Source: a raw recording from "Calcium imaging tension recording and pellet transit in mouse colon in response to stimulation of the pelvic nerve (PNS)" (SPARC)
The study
The authors examine how pelvic nerve stimulation affects colonic motility, using calcium imaging, tension recording and pellet transit in colons excised from adult mice, flushed of contents and perfused with oxygenated Krebs-Ringers at 35 degrees.

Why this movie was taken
It is one of many recordings of calcium and movement in the middle colon; others in the collection express GCaMP6f in nitrergic neurons or Kit-positive interstitial cells of Cajal. Here GCaMP6f is in cholinergic myenteric neurons and GCaMP3 is expressed widely, muscle included. Both share the single grey channel (brighter when calcium rises), so brightness alone does not separate them. Widefield, 20x according to the file name, one panel, gamma 0.8, one fixed contrast. There are 479 frames, each the mean of 5 raw frames, about 0.25 s apart, covering 0 to about 120 s if 0.05 in the file name means seconds per raw frame. Averaging hides faster events. The scale is uncertain. Stimulation is 20 Hz for 10 s; its onset is not clearly given. Movement, focus shifts and bleaching are uncorrected and can change brightness. The recording was not chosen for its content and may be uneventful.

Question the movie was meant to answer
Do calcium signals or tissue movement in the middle colon change around pelvic nerve stimulation, and if so when, where and for how long?

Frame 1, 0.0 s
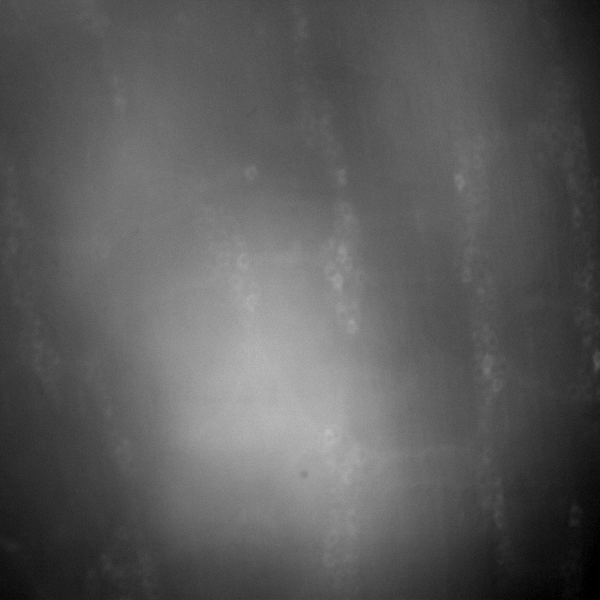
The myenteric plexus, the nerve network between the colon's longitudinal and circular muscle layers, is being filmed here through the wall of an excised mouse colon. Its ganglia appear as roughly parallel, broken chains of cell bodies; in mouse colon such ganglia usually lie along the circular muscle, so the chains probably mark the circumferential axis. Several neurons look like small rings, as expected when GCaMP fills the cytoplasm but largely stays out of the nucleus. They are probably cholinergic, although widely expressed GCaMP3 prevents certainty.

From other work, pelvic nerve fibres carry parasympathetic drive from the sacral cord and excite enteric neurons largely through nicotinic receptors. Excitatory motor neurons then release acetylcholine and tachykinins, raising muscle calcium and causing contraction, while nitrergic neurons relax the muscle; interneurons coordinate the two along the gut. The 20 Hz train tests whether this extrinsic input recruits the circuit.

For now, a few somata stand out modestly within their ganglia, and the chains lie uncrumpled. One frame cannot separate firing from high resting calcium or strong expression. The broad glow across the central and lower ganglia lacks cell outlines, so it probably comes from out-of-focus muscle or deeper wall, and may reflect tissue curvature or illumination as much as calcium.

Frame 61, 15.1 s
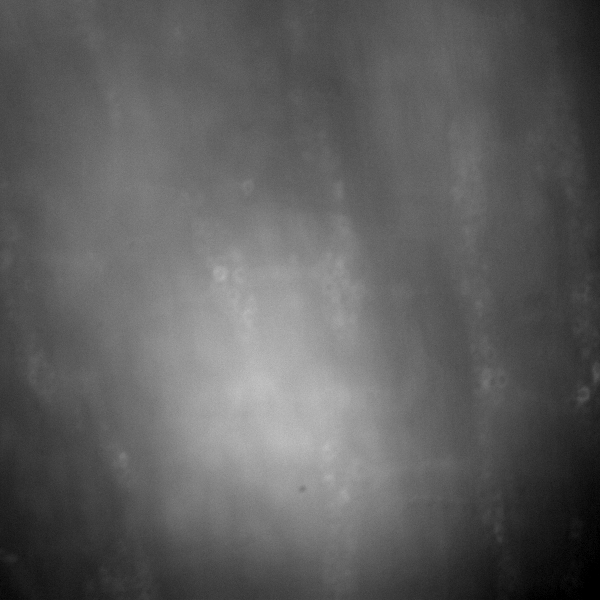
The colon wall is already contracting rhythmically, while a few myenteric neurons fire individually. Diffuse fluorescence rises and falls across the whole field by up to about a tenth, peaking near 2.5, 8.3 and 15.1 s, so the muscle probably has a calcium rhythm of about one cycle every 6 s. In similar preparations, phasic contractions at about 10 per minute persist when nerves are blocked and are attributed to interstitial cells of Cajal driving circular muscle (PMC11937701). The ganglia meanwhile rock as a sheet and slip in and out of focus with little change in spacing, which fits that myogenic activity here or nearby.

In the central-left ganglion, two neighbouring neurons signal in turn. One soma is bright at about 2.5–3 s while the neuron beside it is an ordinary ring; that second neuron begins rising at about 13 s and is bright now, when the first is dim. Focus cannot brighten one and dim the other, so these are probably separate calcium transients from spontaneous or local synaptic activity. No whole ganglion brightens. The dimming of somata farther right accompanies blurring, so it is not evidence of quieting.

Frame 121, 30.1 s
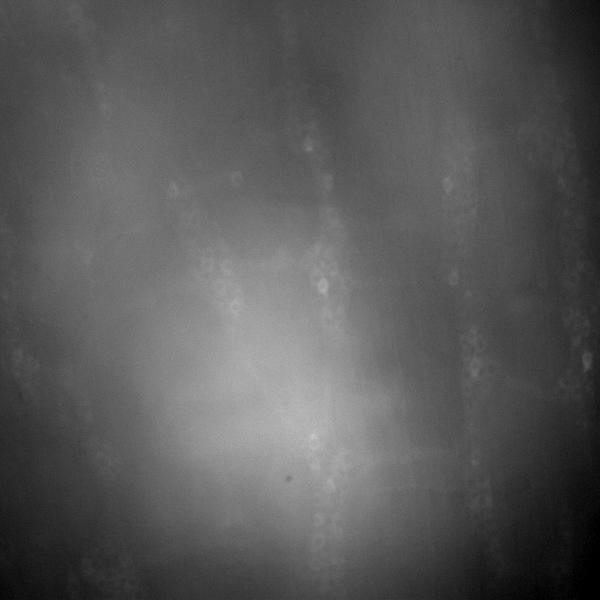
Myenteric neurons are still signalling one at a time, over a steady muscle rhythm, with no shared rise across ganglia. The bright soma in the central-left ganglion flickers about once a second until roughly 20 s, then falls to the level of its ring-shaped neighbours, which strengthens the case for calcium transients over defocus. A neuron at the left margin and another in a lower-left ganglion are bright at 17.6 s, and the lower-left one fades by about 20 s, when a soma in a chain farther right fires for a few seconds. The neuron that was bright at 2.5 s brightens again near 21.6 s, and one high in the central chain rises at about 26.5 s and remains bright at 30.1 s. In similar tissue, most cholinergic neurons are sporadically or constantly active between contractions without following the phasic movements (PMC11937701).

Muscle fluorescence keeps cycling about every 6 s, with peaks near 20.8 and 26.9 s. Streaks parallel to the chains appear in the deeper glow at about the same times, so they are probably circular muscle bundles with phasic calcium rises, although the focus shifts that accompany each cycle help reveal them.

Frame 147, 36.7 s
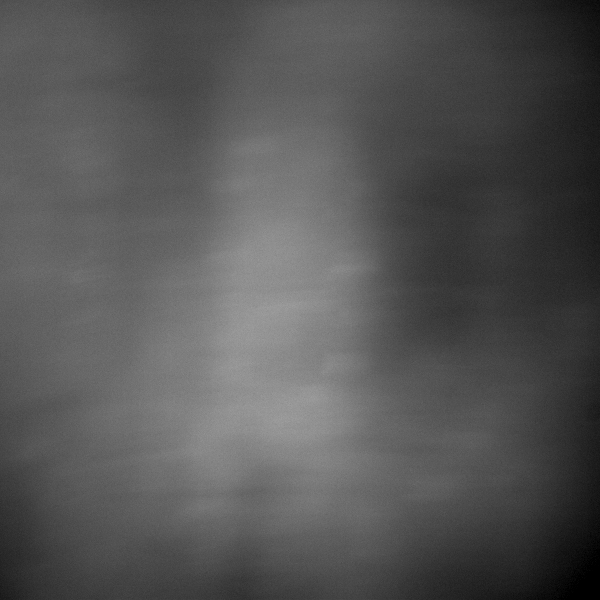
The colon wall has gone from gentle rocking to a large pull along the gut, probably started by pelvic nerve stimulation. Ganglia are nearly stationary until about 32.5 s, then slide together across their chain direction, more than a quarter of the field by 36.2 s and still accelerating. The published protocol for this preparation delivers the 10 s pelvic train 30 s into each 2-minute recording (PMC11937701), and three other cholinergic recordings in this dataset begin a similar large movement at about 33–36 s. No marker is visible here, so the onset remains an inference. In that work the nerve also triggers a contraction of the distal colon within 2–3 s, which could be what drags this segment.

Local circular muscle does not appear to drive this pull. Field-wide fluorescence passes an ordinary phasic peak at 33.1 s, which accounts for the streaks and patchy glow, then falls to about 10% below rest by 36.7 s as detail is lost; defocus and shifted tissue prevent reading that fall as lower calcium.

Between 30 and 33 s no ganglion-wide brightening is visible: only a few of about 150 somata followed exceed their resting range at any moment. Smaller early responses could be missed, and after about 34 s neurons cannot be read.

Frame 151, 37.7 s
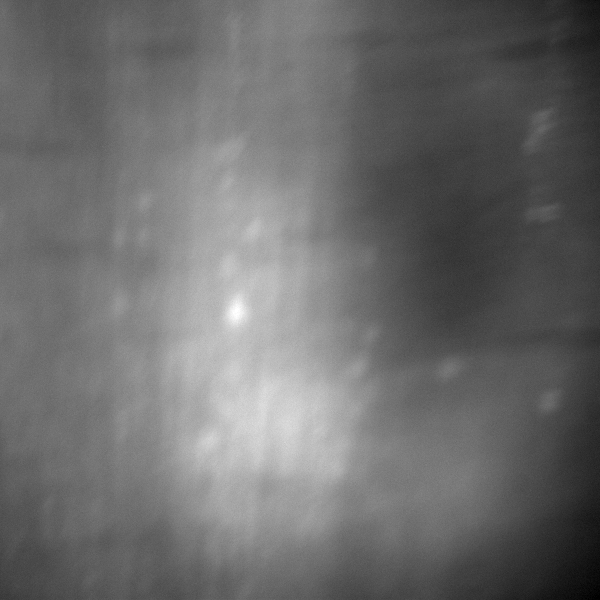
The muscle in this segment now appears to be joining the contraction. Diffuse fluorescence climbs over about a second from roughly 10% below its resting level to 20% above it, across much of the field and most strongly around the lower central ganglia. Sharper focus alone should not brighten such a broad area. In a recording from this dataset with the indicator only in nitrergic neurons, the wall moves nearly as fast without any such field-wide jump, so circular and perhaps longitudinal muscle calcium is probably rising here, though thicker, bunched wall could add signal. The streaks along the chains may be circular bundles, but motion smear now runs the same way.

The wall keeps travelling in the direction of the earlier pull, then the central ganglion slows and veers along its chain by 37.7 s. Neurons in the chain to its right still move mainly across the chains and gain on it slightly, while spacing within the central ganglion barely changes. The sheet is therefore beginning to deform, consistent with local shortening along the gut.

One central neuron brightens sharply between 37.4 and 37.7 s while another farther along its chain does not, suggesting a calcium rise, although reduced smear contributes. Ganglion-wide recruitment cannot yet be judged through the smear.

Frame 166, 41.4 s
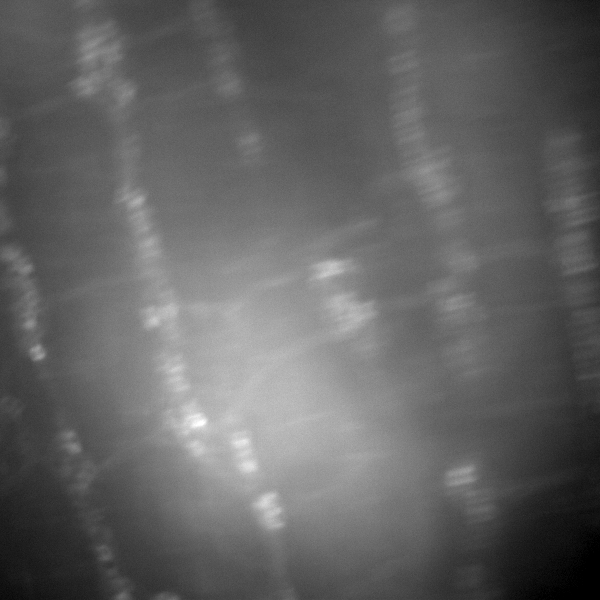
Cholinergic ganglia are now switching on together while the segment is hauled the opposite way. At 38.2 s, fine strands parallel to the ganglia stand out, and diffuse fluorescence peaks at about 38.7 s, some 40% above rest, before falling to about 10% above it by 41.4 s. A first burst of circular muscle calcium is likely, with focus and curvature contributing.

The pull stops at about 38.2 s. Whole chains then sweep back across the chain direction at up to roughly a third of the field per second. They pass their resting position at about 41 s and by 41.4 s lie more than a tenth of the field beyond it. Elastic recoil alone would not carry them past rest, so active shortening on the other side, or locally, is probably drawing them. In spontaneous motor complexes of similar tissue, a first movement is likewise followed by a larger one in reverse, which marks the local contraction (PMC11937701).

From about 39.7 s, somata appear as bright smeared blocks in every chain in view, outside the fixed glow as well as inside it. By 41.4 s about 50 somata exceed a brightness that only about 8–17 reached in resting frames, despite the smear. Smear lowers contrast, so shared neuronal calcium is the best explanation.

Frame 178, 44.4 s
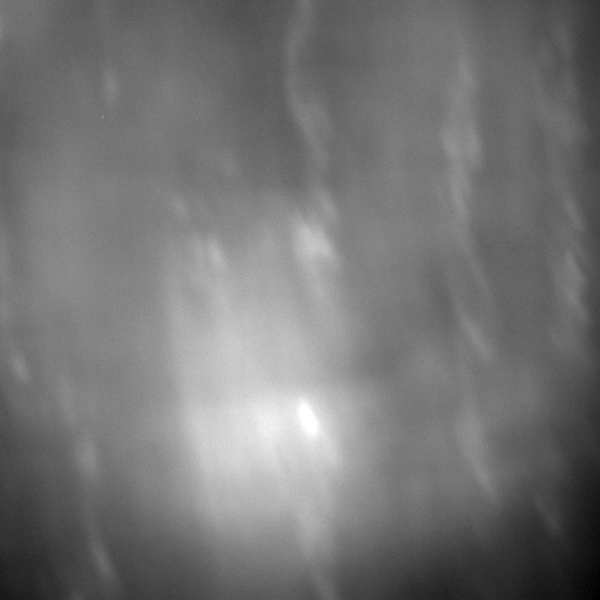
The myenteric plexus is now recruited across every ganglion in view, the clearest neuronal response so far. The sweep ends at about 42 s and the plexus comes briefly into sharp focus: somata shine in all chains, with internodal strands between them. About 93 somata exceed a brightness that 8–17 reached in focused resting frames. In the central-left ganglion, soma brightness above its surroundings is about five times its resting value, and in the central chain nearly three times, although the background there is no brighter than at rest. Focus contributes, but the cells were already brighter while smeared at 41.4 s. Three other cholinergic recordings show bright chains at about 41–44 s. Shared calcium elevation in cholinergic neurons is therefore strongly supported, and its timing fits a reflex started by the pelvic nerve. Cells still differ in brightness, as expected of mixed responders.

The chains then reverse and are pulled the way they first went, fastest around 43–43.5 s, before veering along their own axis by 44.4 s. Field-wide fluorescence is close to rest at 42–43.7 s and rises sharply at about 44 s, so the neuronal response is visible before this second, larger muscle calcium rise. Growing blur, rather than quieting, probably explains the dimmer somata after 42.4 s.

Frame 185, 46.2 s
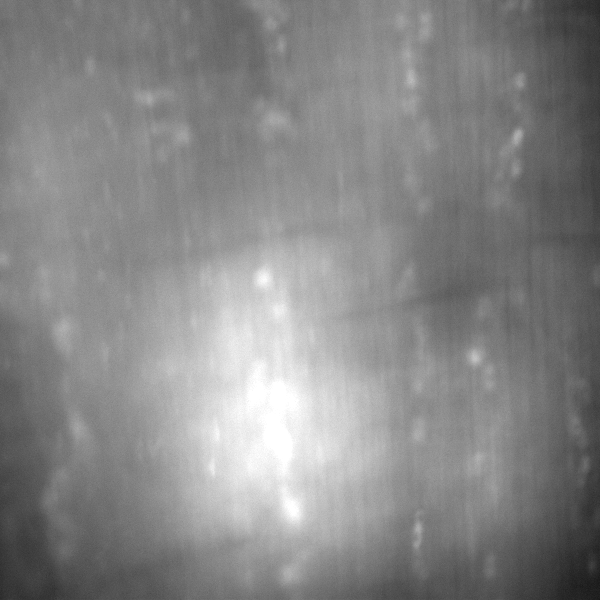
Circular muscle across the segment is now strongly active. The wall veers along the chains: the neuron that stood out at 44.4 s is carried about a quarter of the field, slowing almost to a stop by 46.2 s. Fine strands parallel to the ganglia emerge by 45.7 s, and field-wide fluorescence reaches about 1.6 times its resting level, far beyond the fixed glow. It does not rise smoothly but in steps at about 44.4, 45.2, 45.7 and 46.2 s, nearly in phase in distant parts of the field. Such pulses were absent at rest, and a nitrergic-only recording with comparable movement lacks them, so they are probably muscle calcium pulses. In similar tissue, cholinergic neurons oscillate at about 1.9 Hz during contractions (PMC11937701), and such drive could pace them.

The central ganglion's neurons keep their spacing, so local circular shortening looks small; a dark crease across the chains may nevertheless mark buckling.

Neurons remain bright in several chains, including some outside the glow, so recruitment probably continues. The tight pair fades toward the glow's margin, and neurons within the glow brighten together as the muscle beneath them nears saturation, so individual values there cannot be trusted.

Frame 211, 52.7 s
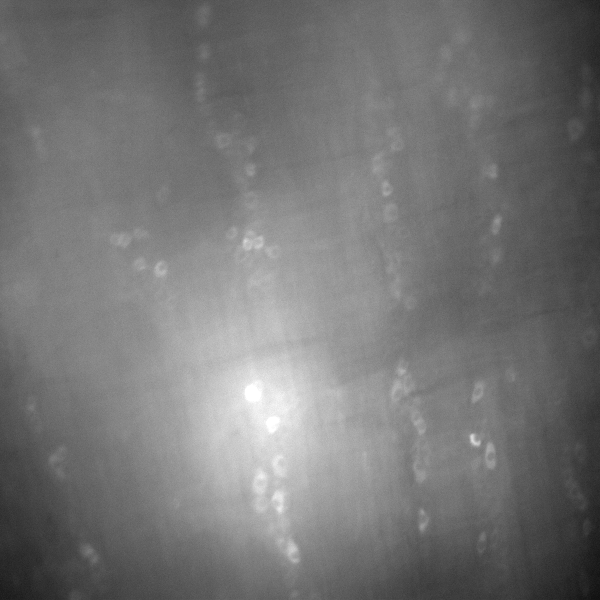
Circular muscle reaches its greatest activity here and then begins to relax, while the neurons stay recruited. Field-wide fluorescence climbs to about 1.8 times rest at 49.2 s and remains about 35% above rest at 52.7 s. Every region rises, including those far from the fixed glow. Pulses ride on this elevation about 1.6 times a second until 50.5 s, with distant regions nearly in phase; the rate approaches the sampling limit. This rhythm fits nerve-driven muscle excitation, since myenteric neurons in similar tissue oscillate near 2 Hz during contractions (PMC11937701).

The wall buckles at 48.5 s, losing the ganglia and forming oblique folds, then fine fibres running nearly along the chains light up across much of the field at 49.5 s. A bright central neuron stays compact, so these are probably circular muscle fibres with high calcium rather than smear, although focus may have moved into their layer. By 52.7 s the fibres have faded and the ganglia refocus, with creases that suggest remaining circumferential compression.

Ring-shaped somata are bright in most chains at 50.2–52.7 s, outside the glow as well as inside it. At 52.7 s 57 exceed the level that 8–17 reached at rest, so neuronal activation probably persists beyond a few selected cells. Those over the core saturate and cannot be judged.

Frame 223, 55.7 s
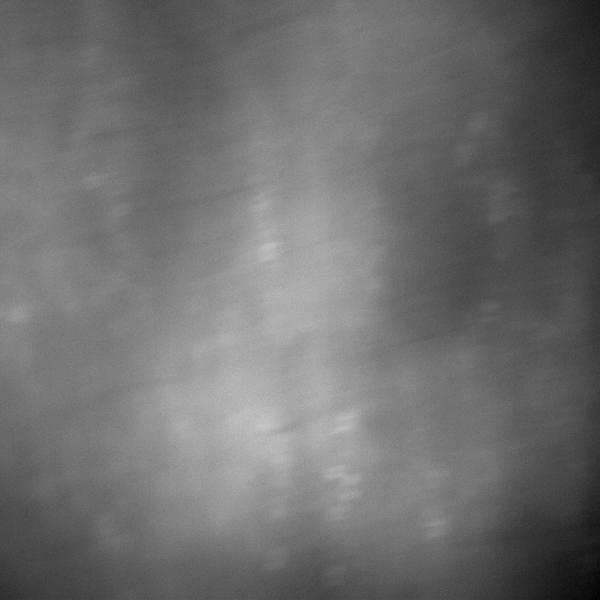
The contraction is still under way, with muscle calcium apparently raised, as the segment is pulled along the gut again. The ganglia barely move until 53.2 s, then accelerate together across their chains in the direction of the first pull, crossing over a fifth of the field and still moving fast at 55.7 s. Chains nearer the leading side travel somewhat farther, so shortening beyond that side is probably stretching and dragging this segment; local longitudinal shortening could add to it. Because fluorescence has not returned to rest since 44 s, this looks like a later phase of one motor complex, rather than a separate contraction.

The field-wide signal is easing from about 1.35 to 1.25 times its resting level and still pulses, now about once a second, at 53.2, 54.2 and 55.2 s. The brightening of the deeper glow beneath nearly stationary neurons at 53.2 s belongs to this series, so a brief muscle calcium pulse is more likely than tilt. The slowing could mean that the nerve drive is waning.

The crease beside one ganglion travels with it, so it belongs to the tissue. Neurons that were bright rings dim as they smear and defocus, so the end of their response cannot be timed.

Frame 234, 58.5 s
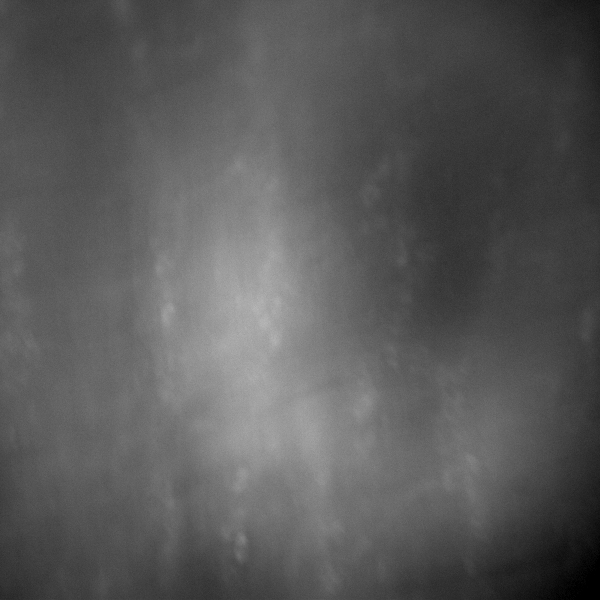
The contraction is ending: muscle activity falls away as the pull runs out. Field-wide fluorescence drops from about 25% above rest to near rest by 58.5 s, in progressively lower pulses at 56.0, 56.7 and 57.5 s. The brief brightening near 56.7 s is thus one pulse on a falling phase, probably of circular muscle calcium; focus and tilt make the final level approximate. The decline began before this movement ended, so the earlier pairing of a slowing pull with rising muscle signal does not recur.

The wall brakes smoothly: a bright neuron pair in the central ganglion crosses the chain direction fast at 55.7 s, slows steadily through 57.2 s and has stopped moving that way by 58.0 s, while still drifting along its chain. Ganglia on either side travel almost equally, with only slightly more shift on the leading side, so this segment is still mostly dragged by shortening elsewhere, with little stretch.

Several somata beside the glow reappear from 57.2 s, some ring-shaped, mainly because smear lessens. They no longer stand out as whole bright chains, which would fit neuronal activity subsiding, but defocus could produce the same loss.

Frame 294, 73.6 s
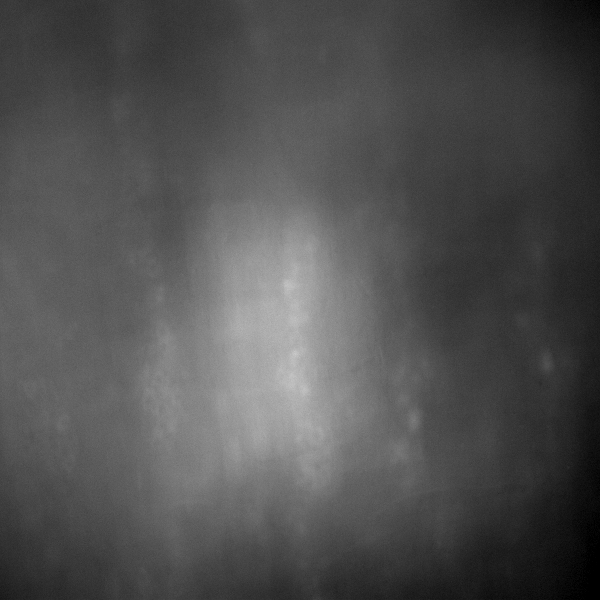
The segment relaxes after the contraction and enters a quiet phase. From about 58.5 s the sheet slides back opposite to the pull by more than a quarter of the field while shifting along its chains, mostly before 66 s, probably by recoil and relaxation. From 66.0 s the ganglia drift little and the oblique creases largely flatten, so compression is easing.

Muscle activity subsides with it. Weak field-wide pulses continue at intervals of 1–2 s, until about 63.5 s, and by about 65 s fluorescence has sunk some 15% below its level before the contraction. Lower muscle calcium is plausible, although bleaching and the new position of the wall could contribute. The brightening of the deeper glow at 68.5 s and its streaks by 73.6 s then resemble the resting rhythm of about one cycle every 6 s.

At 63.5 s, fine streaks run across the chains while nearby somata stay compact. Smear alone cannot explain them; they are probably longitudinal muscle fibres or surface wrinkles, and cannot show that calcium rose. Neurons no longer shine as whole ganglia. One left of the glow stands out from 66.0 to 71.0 s, then dims as its chain moves away, while the opposite chain brightens on entering the glow, so position probably explains much of this. The latest drift follows the pull's direction and could begin another, or be ordinary rocking.

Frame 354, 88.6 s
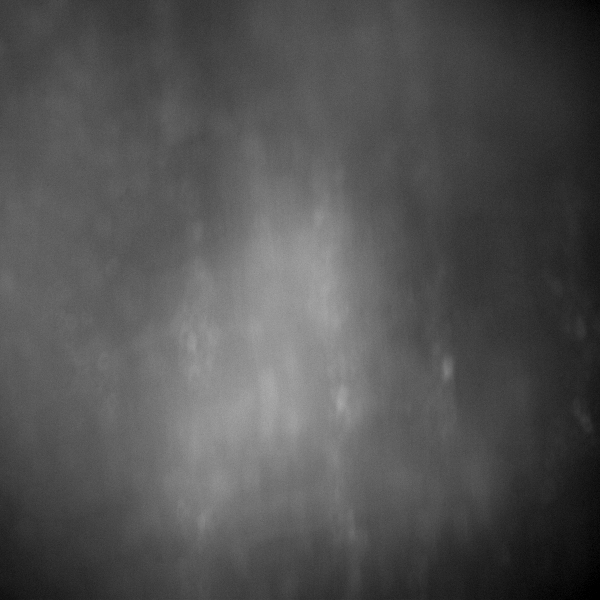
The segment does not make a fourth strong pull: the drift at 73.6 s was not the start of one. The ganglia instead slide slowly the opposite way for about 10 s, crossing roughly a sixth of the field by 83.6 s, then return over half that distance by 86.1 s and nearly stop. Chain spacing barely changes, although the chains tilt around 81–84 s, so the wall is probably recoiling, or being tugged obliquely by a weaker contraction nearby.

Neurons still signal individually. In the central chain, one ring-shaped soma stands out at 76.1 s but not at 78.6 s, while rings below it stay sharp, suggesting a brief calcium transient. A soma lower in the chain is conspicuous from 83.6 to 88.6 s, away from the glow's core, while its neighbours stay dim; sustained activity is likely. The bright neuron in the next chain persists throughout, so strong expression is possible.

Patches between chains at 88.6 s may be circular muscle calcium, but nearby somata are elongated the same way, so smear contributes. Pelvic recruitment remains unproven.

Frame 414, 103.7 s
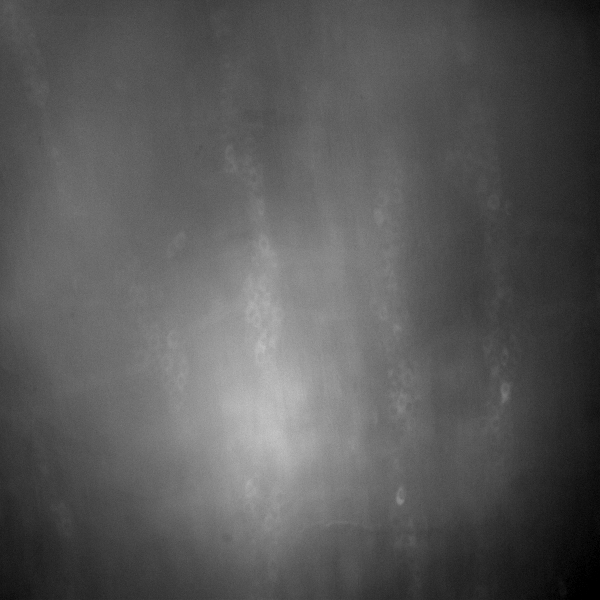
The colon wall stays mechanically quiet, drifting back from the pulled position and rocking along the circular muscle axis without another strong contraction. The ganglia move opposite to the earlier pulls by about a tenth of the field, mostly between 96.2 and 101.2 s, then slip back slightly. Chain spacing hardly changes, so the sheet is recoiling passively or being tugged from outside.

Circular muscle has probably resumed its phasic rhythm. At 93.6 s, bright chain-parallel bundles fill the lower and central wall where it was smooth at 91.1 s, then vanish by 96.2 s. They coincide with a field-wide fluorescence peak at about 93.9 s, followed by another near 99.4 s, close to the resting interval of about 6 s. Weaker streaks at 98.7 and 103.7 s coincide with displacement in one direction along the chains. This suggests that local calcium rises drive the rocking, although focus shifting with each rock could also reveal the bundles.

A soma low in the central chain is bright around its dark nucleus at 101.2 and 103.7 s but inconspicuous at 98.7 s, probably an individual calcium rise. The ganglion entering the glow brightens mainly through position, so no shared neuronal response is shown.

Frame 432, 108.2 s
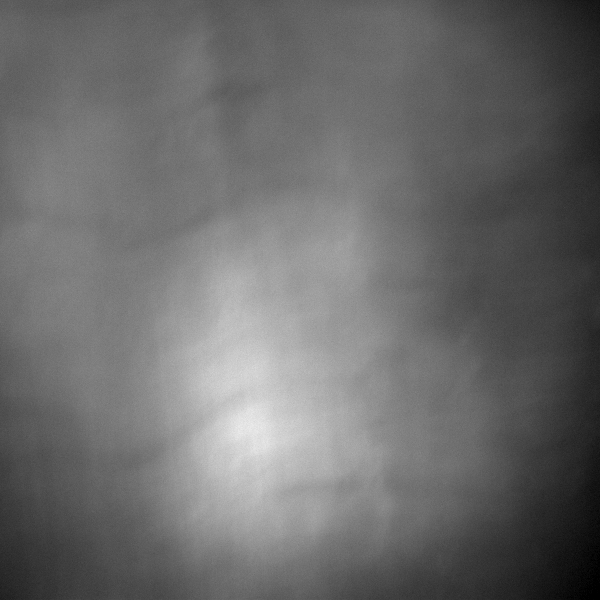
Another strong contraction appears to be starting, roughly 50 s after the last pull, and this time the segment probably begins by shortening around its circumference rather than being dragged along the gut. The ganglia slide along their chains from 104.4 s with little sideways travel, and soften until no neuron is clear by 108.2 s. The slow loss of focus suggests the wall is lifting or thickening.

Diffuse signal rises in field-wide steps at about 106.2, 107.4 and 108.2 s, the last about 20% above the resting level, well beyond the fixed glow. Circular muscle calcium is probably pulsing again, as in the earlier contraction, although bunched tissue and wall tilt could add brightness and no sharp fibres confirm it. Oblique folds also appear between 107.4 and 108.2 s, running broadly across the chain direction. If the chains follow the circular muscle, circumferential shortening would buckle the wall this way, much as at 48.5 s.

The low central soma bright at 103.7 s fades by 105.2 s as it moves and blurs, so its activity is unclear. No shared neuronal rise is visible before focus is lost. If the pelvic train came at 30–40 s, as in the published protocol (PMC11937701), this onset is more than a minute later and need not be driven by it.

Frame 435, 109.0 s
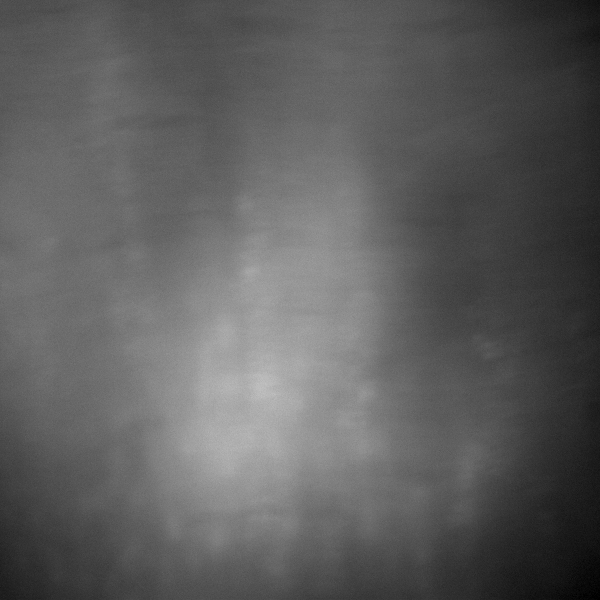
The segment changes from local buckling to being pulled along the gut, so this contraction includes the same kind of drag as the earlier one. Two creases travel together across the chain direction, the way the earlier pulls went, covering over a tenth of the field, fastest around 108.5–108.7 s and slowing by 109.0 s. Their similar paths suggest the wall moves mainly as a sheet, probably drawn by a neighbouring contracting segment or by longitudinal muscle.

Diffuse signal falls over the same 0.8 s, most in the central glow, while the folds soften and blurred somata reappear in several chains. This fall follows the third of a run of field-wide pulses roughly a second apart, so it is probably partly the falling side of a muscle calcium pulse. The bunched wall flattening as focus returns would also dim it, and one fall cannot separate the two.

The returning somata look only modestly bright, with no ganglion standing out as a group, so neuronal recruitment in this contraction is not shown; blur could hide it.

